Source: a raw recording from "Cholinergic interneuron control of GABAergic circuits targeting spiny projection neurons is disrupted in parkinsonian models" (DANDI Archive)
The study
Cholinergic interneurons release acetylcholine, which acts on GABAergic interneurons that regulate spiny projection neurons. The authors compare this circuit in control and Parkinson's-model mice.

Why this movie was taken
It is one of many repeated trials imaging electrically evoked acetylcholine release in both groups; it was not chosen for what it shows. It is from a Parkinson's-model mouse (C57BL/6 male; keyword dopamine depletion): mouse 2, slice 3, field 1, trial 3. A live 280 µm sagittal slice of striatum is imaged by two-photon at 920 nm. GRAB-ACh3.0 is a membrane sensor that brightens when it binds extracellular acetylcholine. Left: fluorescence, fixed contrast. Right: dF/F against the 3 s before the pulse, black -20% to white +150%, more heavily smoothed. The field is a disc 50 µm across (0.13 µm per displayed pixel); black corners and central dot are unscanned; fine flicker is photon noise. The clip has 202 frames, about 0.05 s apart, from 0 to 10.33 s. A single electrical pulse is logged at 4.95 s, from a bipolar electrode outside the field. Smoothing over 3 frames slightly blurs timing; motion and bleaching are uncorrected. No cell or structure is labelled.

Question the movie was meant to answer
Does the sensor signal change around the single pulse in this field and, if so, when, where, by how much and for how long?

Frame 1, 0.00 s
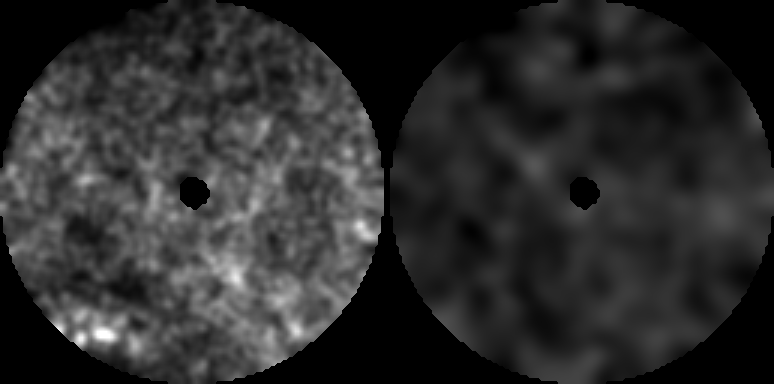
The striatal neuropil here is at rest, with nearly five seconds to go before the pulse. It is a mesh of spiny projection neuron dendrites, GABAergic interneuron processes, glia and incoming axons. From other work, cholinergic interneurons are only 1-2% of striatal neurons, but their dense axons reach nearly all of this mesh. Many fire spontaneously in slices, and diffusion and acetylcholinesterase together remove what they release. Dopamine normally restrains them through D2 receptors, a brake that should be weakened in this dopamine-depletion model.

The pulse should excite cholinergic axons directly, along with other fibres, and GRAB-ACh3.0 will report how much acetylcholine reaches the sensor-bearing membranes and how long it stays.

For now, sensor fluorescence is spread through the tissue as a fine mottle, as expected for membranes too thin and crowded to resolve. Several dim, rounded patches several micrometres wide are probably cell bodies, whose interiors lack membrane sensor; the few brightest spots could be dense sensor expression or autofluorescence. dF/F averages about 4% above its pre-pulse reference, with patchiness that photon noise can explain, so no release event stands out. Steady tonic acetylcholine could still be present, because dF/F shows only departures from baseline.

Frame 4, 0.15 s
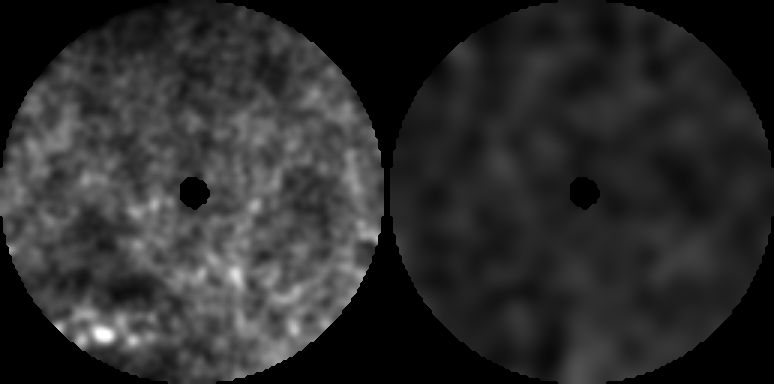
The striatal tissue stays at rest, with no acetylcholine release that stands out in this 0.15 s. The faint dF/F patches rearrange between neighbouring frames without growing or spreading, and the field average holds about 4% above its pre-pulse reference. In other fields of this dataset, GRAB-ACh3.0 signals evoked by one pulse take roughly 0.15-0.3 s to halve, so a sizeable release event should have brightened one place and lingered there across these frames. Photon noise therefore explains the patches better. Cholinergic axons may still be firing singly, but any release is too small, too scattered or too steady to detect here.

The broad dim areas persist in raw fluorescence while the fine mottle flickers, so they are real structure, which supports the reading of cell bodies surrounded by sensor-bearing neuropil. The brightest spot also persists. A smaller bright spot at the field's edge fades, but with no matching change in the surrounding neuropil; noise is likelier than a local fall in acetylcholine.

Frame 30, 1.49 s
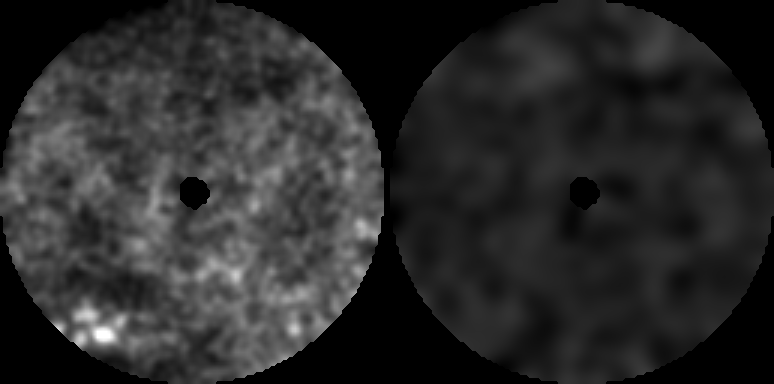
The striatal neuropil remains at rest, and over these 1.3 s no acetylcholine release rises above the noise. Faint dF/F patches appear in different places from one sampled moment to the next, with none growing or spreading. The patches at 1.49 s lie where raw fluorescence is low, so few photons probably exaggerate them; whether they persist will test that.

The field average slides gently, from about 4% to about 2% above its pre-pulse reference. The slide is gradual and shared by bright, dim and probable cell-body tissue alike, so slow bleaching explains it better than falling acetylcholine, although a slow fall in tone could add to it. Apart from this, acetylcholine tone is probably steady, with release from spontaneously active cholinergic axons balanced by clearance, though very low tone would look the same.

The spot that had faded at the field's edge is visible again, supporting noise over a lasting loss. The dim probable cell bodies stay in place.

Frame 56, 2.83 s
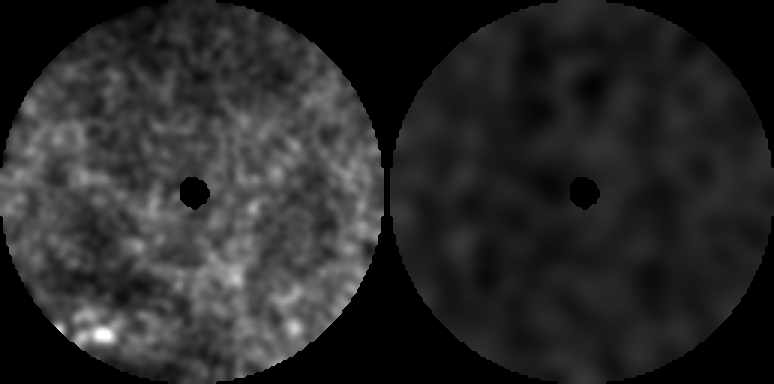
The striatal neuropil stays at rest, and no acetylcholine transient stands out from the noise over this 1.3 s. The faint dF/F patches seen at 1.49 s over dim tissue are gone by 1.70 s, and a later one beside a probable cell body at 1.95 s is gone by 2.16 s. Neither leaves the lingering, fading signal expected of GRAB-ACh3.0 after sizeable release, which supports photon noise as their source.

Cholinergic interneurons in slices typically fire a few times per second, so axons crossing this field have probably fired during the interval. Unsynchronised spikes, each releasing little transmitter that acetylcholinesterase quickly clears, would blend into a steady tone that dF/F cannot show; silent axons would look the same.

From about 1.95 s the tissue is inside its own reference window, so an average near zero is now partly built in, and only brief departures would be informative. The probable cell bodies and the brightest spot hold their places, so the tissue is stable enough for before-and-after comparison.

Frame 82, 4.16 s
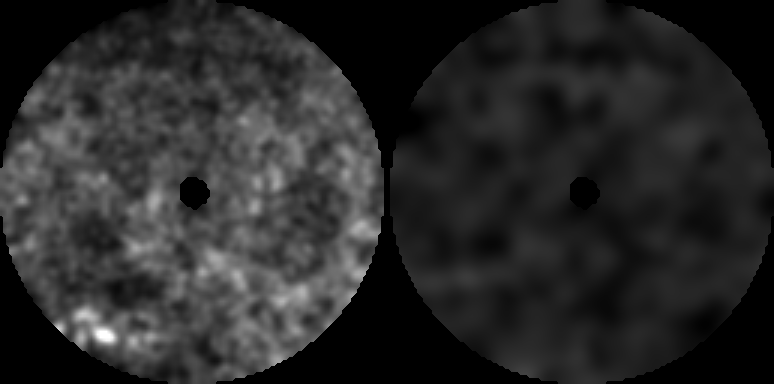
The striatal neuropil is still at rest 0.8 s before the pulse, with no acetylcholine release standing out from the noise. The clearest small dF/F rise, near the dim tissue beside the brightest spot at 3.96 s, is gone by 4.16 s, as is a dip next to the unscanned centre. Dips and rises come and go alike, which fits photon noise better than release, since release should push GRAB-ACh3.0 upward and then fade gradually. Any tonic acetylcholine is therefore probably steady, though spontaneous release below the noise cannot be excluded.

The clearest dim oval, on the side opposite the brightest spot, stays in place and is roughly 10 µm wide. That suits a spiny projection neuron's cell body better than the larger one typical of a cholinergic interneuron, although a section through a cell's edge would look smaller. Any evoked acetylcholine here would then probably come from axons whose cell bodies lie elsewhere.

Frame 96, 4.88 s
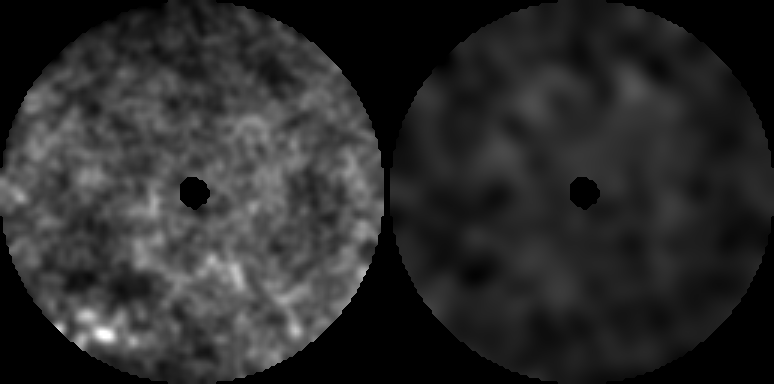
The striatal neuropil stays at rest through most of this interval, then GRAB-ACh3.0 shows a small rise at 4.88 s, in the frame labelled just before the logged pulse. A small dF/F rise beside the unscanned centre at 4.42 s is gone by 4.52 s, too brief for the decay expected after sizeable release, so it is probably noise.

At 4.88 s the field average lifts by about 3-4%, clearly more than its usual fluctuation. The lift is concentrated around the unscanned centre, at roughly 6-9%, while the rim stays at baseline or slightly below. Noise alone is therefore unlikely. The three-frame smoothing mixes in part of the next raw frame, which spans the pulse, so this is most simply the first evoked acetylcholine carried backward in time; its central bias would follow if each scan reaches the centre last. A spontaneous release at this exact moment is possible but less likely, and this is not evidence of release before stimulation.

The probable cell bodies and brightest spot hold their places, so gross tissue movement is an unlikely cause.

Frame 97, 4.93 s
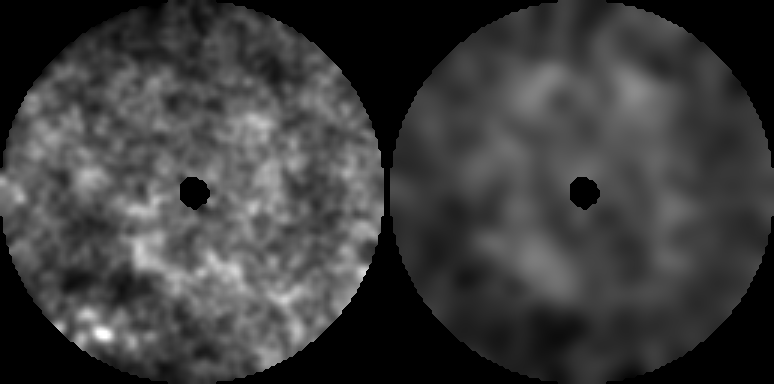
Cholinergic axons are now probably releasing acetylcholine together, because GRAB-ACh3.0 brightens across most of the neuropil within one frame. Average dF/F climbs from about 3% to 23%, reaching roughly 30-35% over the central half of the field and near 70% in the brightest patch, and the raw fluorescence brightens too. This jump marks the start of an evoked response. The label precedes the logged pulse by 0.02 s, but frame duration and smoothing can account for that; a coincident spontaneous volley is possible but less likely.

The outer third of the field lags at roughly 12-15%. The same centre-first order appears in other recordings of this dataset, control and Parkinson's-model alike, so it probably reflects a scan that reaches the centre later in each frame, and thus longer after the pulse, rather than acetylcholine spreading outward. Release itself therefore looks nearly simultaneous, as expected if one pulse excites many axons and acetylcholine needs to diffuse only micrometres to sensor. Dim tissue near the brightest spot scarcely responds, perhaps because release sites or responsive sensor are few there.

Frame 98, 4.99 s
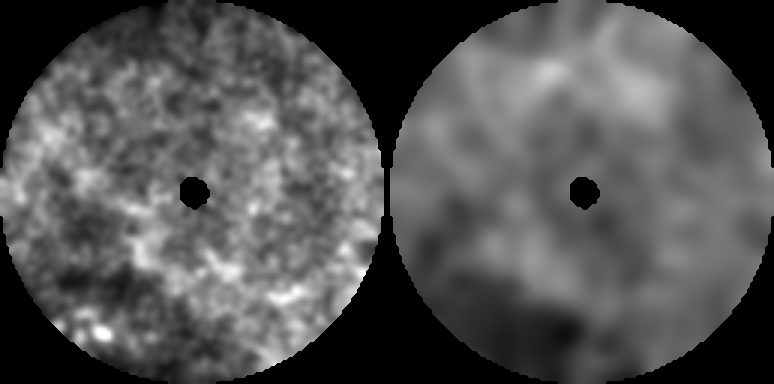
The synchronous acetylcholine release is now unmistakable: within one more frame GRAB-ACh3.0 roughly doubles its rise, to about 50% dF/F averaged over the field, with peaks near 110%, and raw fluorescence brightens too. Strong patches overlap those at 4.93 s, though smoothing makes neighbouring frames share signal. Nearly all of the rim that lagged has joined in, so its earlier weakness was mostly a matter of when it was scanned, not a lack of release sites.

The two-frame climb is mostly what smoothing would make of a sudden jump; around the centre the signal is already at its highest, within about 0.05 s of the pulse. Sensor binding and short-range acetylcholine spread must fit largely within that time, and continued release is not needed.

A strip roughly 20 by 12 µm, extending from around the brightest spot along the rim, stays near zero. Its baseline fluorescence is about as high as elsewhere, which suggests autofluorescence or sensor that acetylcholine cannot reach or activate, perhaps in a cell body or fibre bundle, more than an empty vessel. The spot's own failure to brighten also fits autofluorescence better than dense, responsive surface sensor.

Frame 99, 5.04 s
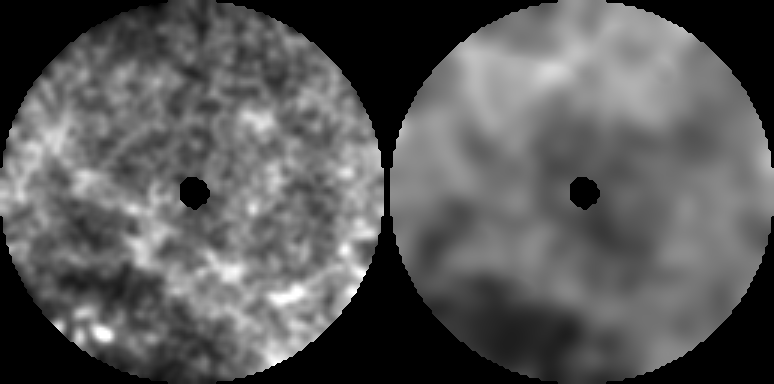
The acetylcholine signal is now at or near its peak, averaging about 56% dF/F over the field. GRAB-ACh3.0 still brightens in the neuropil farthest from the brightest spot, from roughly 70% to 80-90%, with a persistent peak near 120%, while around the unscanned centre it slips from about 46% to 43%. The split in timing probably reflects the scan again: if the centre is sampled later in each frame, it passes its peak a frame earlier than the rim, so it need not mean that acetylcholine keeps rising in one region while falling in another.

The difference in height is real as a fractional change but misleading as a map of release. Resting fluorescence is about a third lower in the strong region than around the centre, and the absolute brightening differs by only about a fifth. Much of the twofold contrast in dF/F therefore comes from a lower baseline, perhaps less sensor-bound background or out-of-focus light. The separate patches merge into a broader bright band, which fits many overlapping release sites, though noise averaging would look similar.

The unresponsive tissue near the brightest spot remains below 10%, so timing alone is now a poor explanation. It probably lacks responsive sensor membrane, local release, or both.

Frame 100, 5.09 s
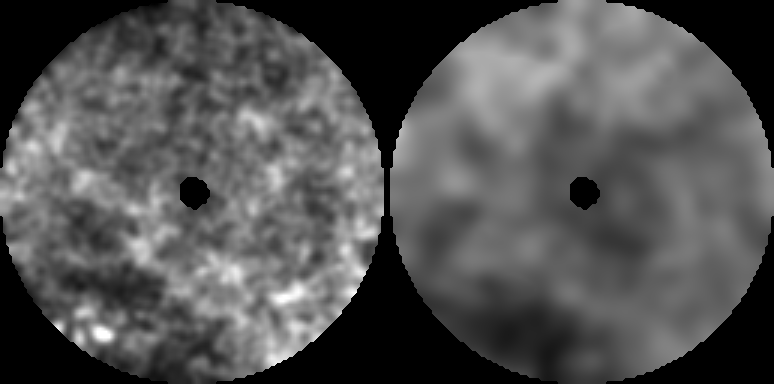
Acetylcholine binding at the sensor has stopped climbing and is probably just past its peak, about 0.1 s after the pulse. In the strongly responding neuropil farthest from the brightest spot, GRAB-ACh3.0 slips from roughly 80-90% to 70-80% dF/F, and its local peak falls from about 120% to near 100%. Around the unscanned centre it falls to about 37%. The field average drops from 56% to 48%, far more than noise, so the turn is real.

Release from a single pulse is probably brief, but what holds the signal up afterwards is less certain. Acetylcholinesterase need not end it within milliseconds: modelling of striatum gives diffusion the main role close to release sites and puts clearance at hundreds of milliseconds farther away (PMC8878708), and an acetylcholinesterase inhibitor prolongs GRAB-ACh3.0 signals in striatal slices (PMC13449880). The remaining signal therefore probably mixes lingering acetylcholine with unbinding from the sensor. The strong and weak regions keep their places, with no sign of acetylcholine spreading into the unresponsive tissue, which stays near zero.

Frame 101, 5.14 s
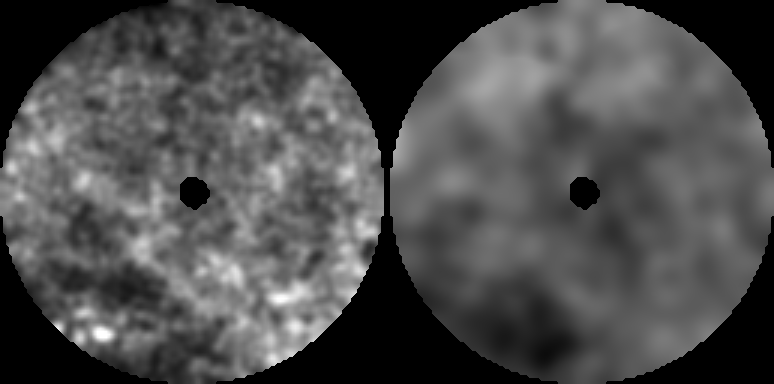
The acetylcholine signal is now clearly decaying, as this second consecutive fall confirms the turn suggested at 5.09 s. In the strongly responding neuropil farthest from the brightest spot, GRAB-ACh3.0 slips from roughly 75-80% to 65-70% dF/F, with the highest patches near 90%. Around the unscanned centre it stays near 30%, with small local rises and falls that look like noise.

The fall is far slower than the onset, which fits a brief burst of release followed by acetylcholine clearance and gradual unbinding from the sensor. The strong region loses more in absolute terms, but its fractional loss is too close to the noise to show that clearance differs between regions.

The bright band softens in place without spreading outward, so local loss of bound acetylcholine explains the change better than movement into neighbouring tissue. The unresponsive area stays near zero, and no second wave of release appears.

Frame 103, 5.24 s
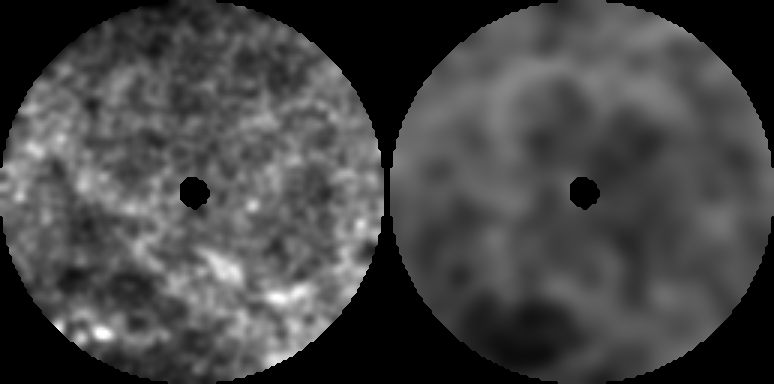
The acetylcholine signal keeps decaying about 0.3 s after the pulse, and the decline is now shared across both strong and weak neuropil. GRAB-ACh3.0 falls from roughly 65-70% to 45-55% dF/F in the strongly responding region, and from about 30% to 20-25% around the unscanned centre. The field has lost roughly two-fifths of its peak in 0.2 s, a smooth decline with no plateau or second rise. That suits one burst of release followed by clearance and sensor unbinding, and gives no sign of a repeated volley, although a small tail of delayed release would be hidden in it.

As the strong band fades it breaks up, leaving a ring roughly 15 µm across around weaker tissue. Sensor membrane around a cell body could look like this, but raw fluorescence shows no convincing matching outline and the interior responded strongly before, so uneven decay plus noise is likelier. Persistence would test that. The unresponsive tissue near the brightest spot stays near zero, giving no sign of late acetylcholine arrival.

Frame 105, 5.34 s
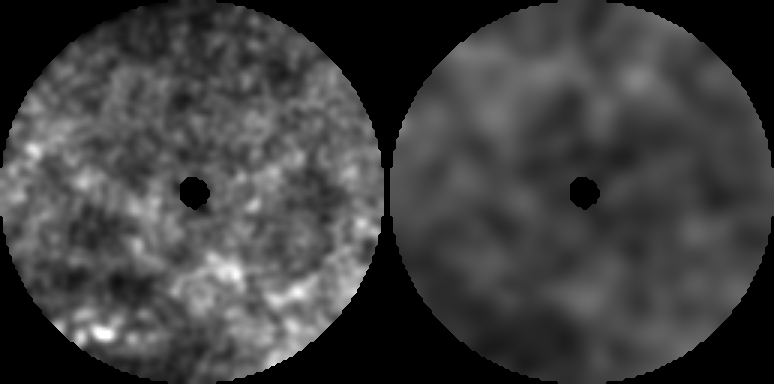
The acetylcholine signal keeps fading about 0.4 s after the pulse, with no sign of renewed release. Across the strongly responding neuropil, GRAB-ACh3.0 falls from roughly 45-55% to 35-45% dF/F, while the weaker tissue around the unscanned centre slips only slightly, to about 15-20%. The field has passed half its peak, with a half-decay of about 0.28 s from the peak. Under the same stimulus, some other fields of this dataset, from control mice and from another Parkinson's-model slice, halve in about 0.15 s. The sensor can therefore relax at least that fast under those conditions, so its unbinding alone is unlikely to set the slower pace here. Slower clearance or a tail of delayed release probably contributes, although slice conditions or sensor expression could also differ.

The ring seen at 5.24 s is still partly there at 5.29 s but has broken into separate patches by 5.34 s. This weakens the idea of sensor membrane around a cell body and favours uneven decay plus noise. One remaining patch looks brighter, but its neighbours dim, so a new local release event is unlikely.

The unresponsive tissue near the brightest spot stays within a few percent of zero, a change within the noise rather than convincing late acetylcholine arrival.

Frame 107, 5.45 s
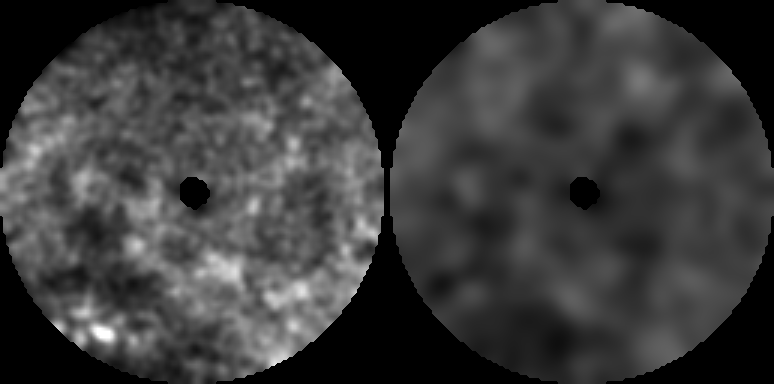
The acetylcholine signal keeps draining away about 0.5 s after the pulse, and the loss is slowing in absolute terms, as expected for a roughly exponential decay once synchronous release has ended. Across the strongly responding neuropil, GRAB-ACh3.0 slips from roughly 35-45% to 25-35% dF/F, and around the unscanned centre it falls to about 15%. The two regions are converging because the strong one had more to lose, so this need not mean faster clearance there.

The locally bright patch noted at 5.34 s persists without growing or spreading, which further weakens the idea of new release. It could be a well-placed cluster of sensor, or noise carried between overlapping smoothed frames.

One small area drops close to zero at 5.40 s and stays low. It overlies one of the dim probable cell bodies, where little sensor membrane and few photons make dF/F unreliable, so faster local clearance is not required. The unresponsive tissue near the brightest spot remains near zero.

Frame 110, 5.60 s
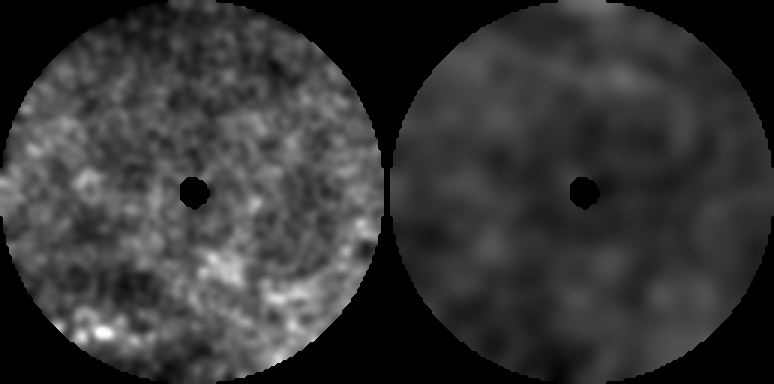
The acetylcholine signal is still decaying about 0.65 s after the pulse, and GRAB-ACh3.0 is now closing in on its resting level across the neuropil. The strongly responding region slips from roughly 25-35% to 15-25% dF/F, while tissue around the unscanned centre is near 5-10%. With about a quarter of the peak left, the tail is consistent with the half-decay of roughly 0.3 s noted earlier. No step or rebound suggests that cholinergic axons have fired together again.

The locally bright patch followed since 5.34 s fades into a faint streak, which argues against sustained local release there. The smallest near-zero areas over dim tissue also shift or fill in by 5.60 s, so photon noise explains them better than fast local clearance. Tissue near the brightest spot stays close to zero; it stands out less mainly because the surrounding neuropil has dimmed, so acetylcholine need not have spread into it.

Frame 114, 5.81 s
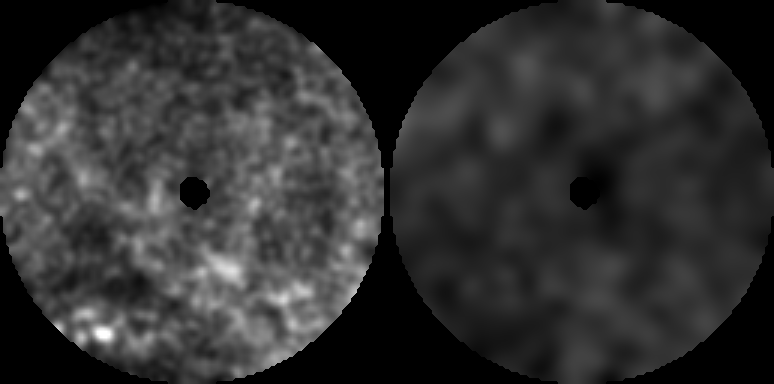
The evoked acetylcholine signal has nearly run out about 0.85 s after the pulse, and the remaining loss is slow, as expected for the last sensor-bound transmitter unbinding with no new supply. Across the strongly responding neuropil, GRAB-ACh3.0 slips from roughly 15-25% to 10-20% dF/F, while tissue around the unscanned centre falls to about 0-5%. The residue is therefore still slightly stronger where the response was largest, which argues against a late field-wide release or a general baseline shift.

A spot about 3 µm wide brightens to near 30% by 5.76 s and remains at 5.81 s. Spontaneous release from a cholinergic axon could do this, but three-frame smoothing can stretch one noisy frame that far, so noise is likelier unless it lingers. A dip below zero beside the unscanned centre is equally local and probably noise at the scan edge, not a fall in acetylcholine tone. The tissue near the brightest spot stays close to zero.

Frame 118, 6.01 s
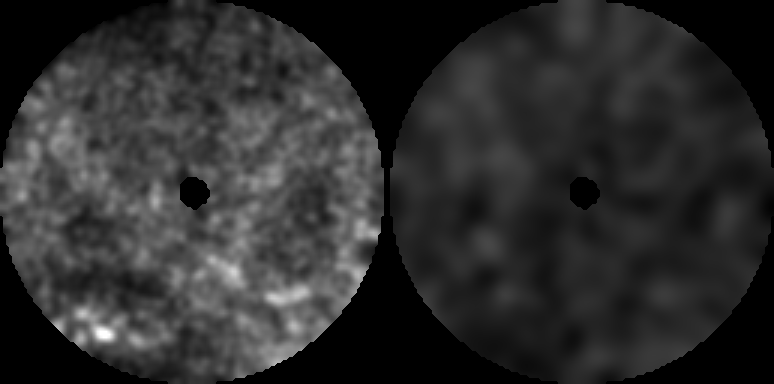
Acetylcholine signalling in this neuropil is now almost back to its resting level, about 1.05 s after the pulse. In the region that responded most strongly, GRAB-ACh3.0 slips from roughly 10-20% to 5-15% dF/F, while tissue around the unscanned centre hovers near 0-5%. The change is close to the noise, but it continues the earlier smooth decline, so the last sensor-bound acetylcholine is probably still unbinding with no new synchronous release.

The small spot seen at 5.76-5.81 s weakens through 5.91 s and has merged into a faint, broad patch by 5.96 s. That short life fits smoothed noise better than a lasting release event, though a tiny spontaneous one cannot be excluded. The dip beside the unscanned centre largely fills in too, which weighs against a local loss of acetylcholine tone. New faint spots by 6.01 s lie over or beside the dim probable cell bodies, where few photons make dF/F unreliable.

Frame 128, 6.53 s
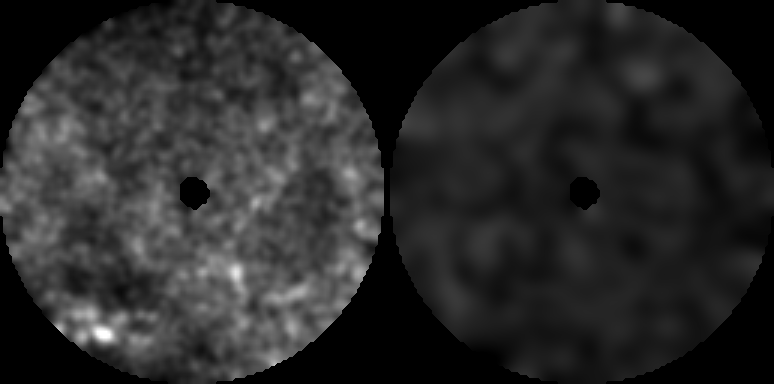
The neuropil has almost returned to acetylcholine rest, about 1.6 s after the pulse. GRAB-ACh3.0 stays faintly raised, near 10-15% dF/F, in part of the strongly responding region until about 6.27 s. By 6.37 s that residue is hard to tell from noise at any one place. Averaged over the field and allowing for slow bleaching, about 3% remains at 6.37 s and 2% at 6.53 s, so the last evoked signal is still draining. It lingers in tissue that responded strongly, as expected for the end of one decay.

No field-wide drop below baseline follows in this interval. In other work, cholinergic interneurons pause after synchronous excitation, a pause that dopamine promotes through D2 receptors and that is lost in parkinsonian mice made dyskinetic by L-DOPA (PMC12187130). A pause could lower acetylcholine tone. Its absence here could reflect weakened dopamine signalling, but tone may simply be too low for a pause to show, or the tail may hide it.

The spots over probable cell bodies at 6.01 s are gone by 6.12 s, supporting noise. A new spot at 6.53 s is equally isolated and needs to persist before it suggests release.

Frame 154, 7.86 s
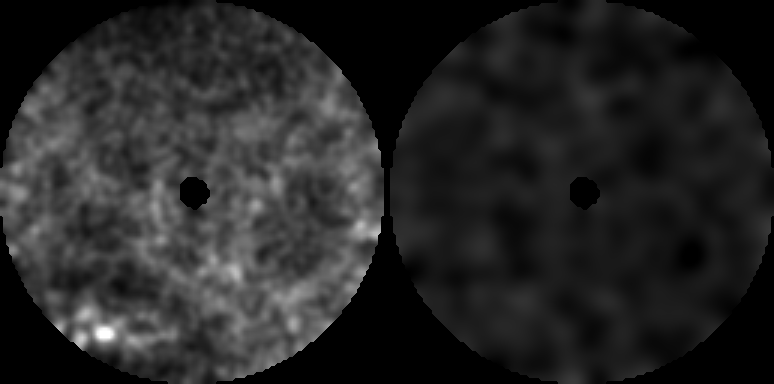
The neuropil settles to acetylcholine rest by about 6.7-6.9 s and stays there through 2.9 s after the pulse, in both the strong and weak regions. This supports the earlier reading that the released transmitter was cleared completely, leaving no lasting rise in tone. Any ongoing release from spontaneously active cholinergic axons is probably again balanced by clearance.

The isolated spot at 6.53 s is gone by 6.73 s. Others at 7.20 and 7.66 s appear nearby but not in the same place, over tissue with low raw fluorescence, so photon noise explains them better than a repeatedly active release site. The dip at 7.86 s lies over the clearest probable cell body, where dF/F is similarly unreliable.

The field average now lies about 3% below its pre-pulse reference. This continues the slow slide seen before the pulse, at about the same 0.6-0.8% per second, and tissue that did not respond to acetylcholine loses at least as much. Bleaching therefore explains it better than a delayed fall in tone, and it is not evidence of a cholinergic pause.

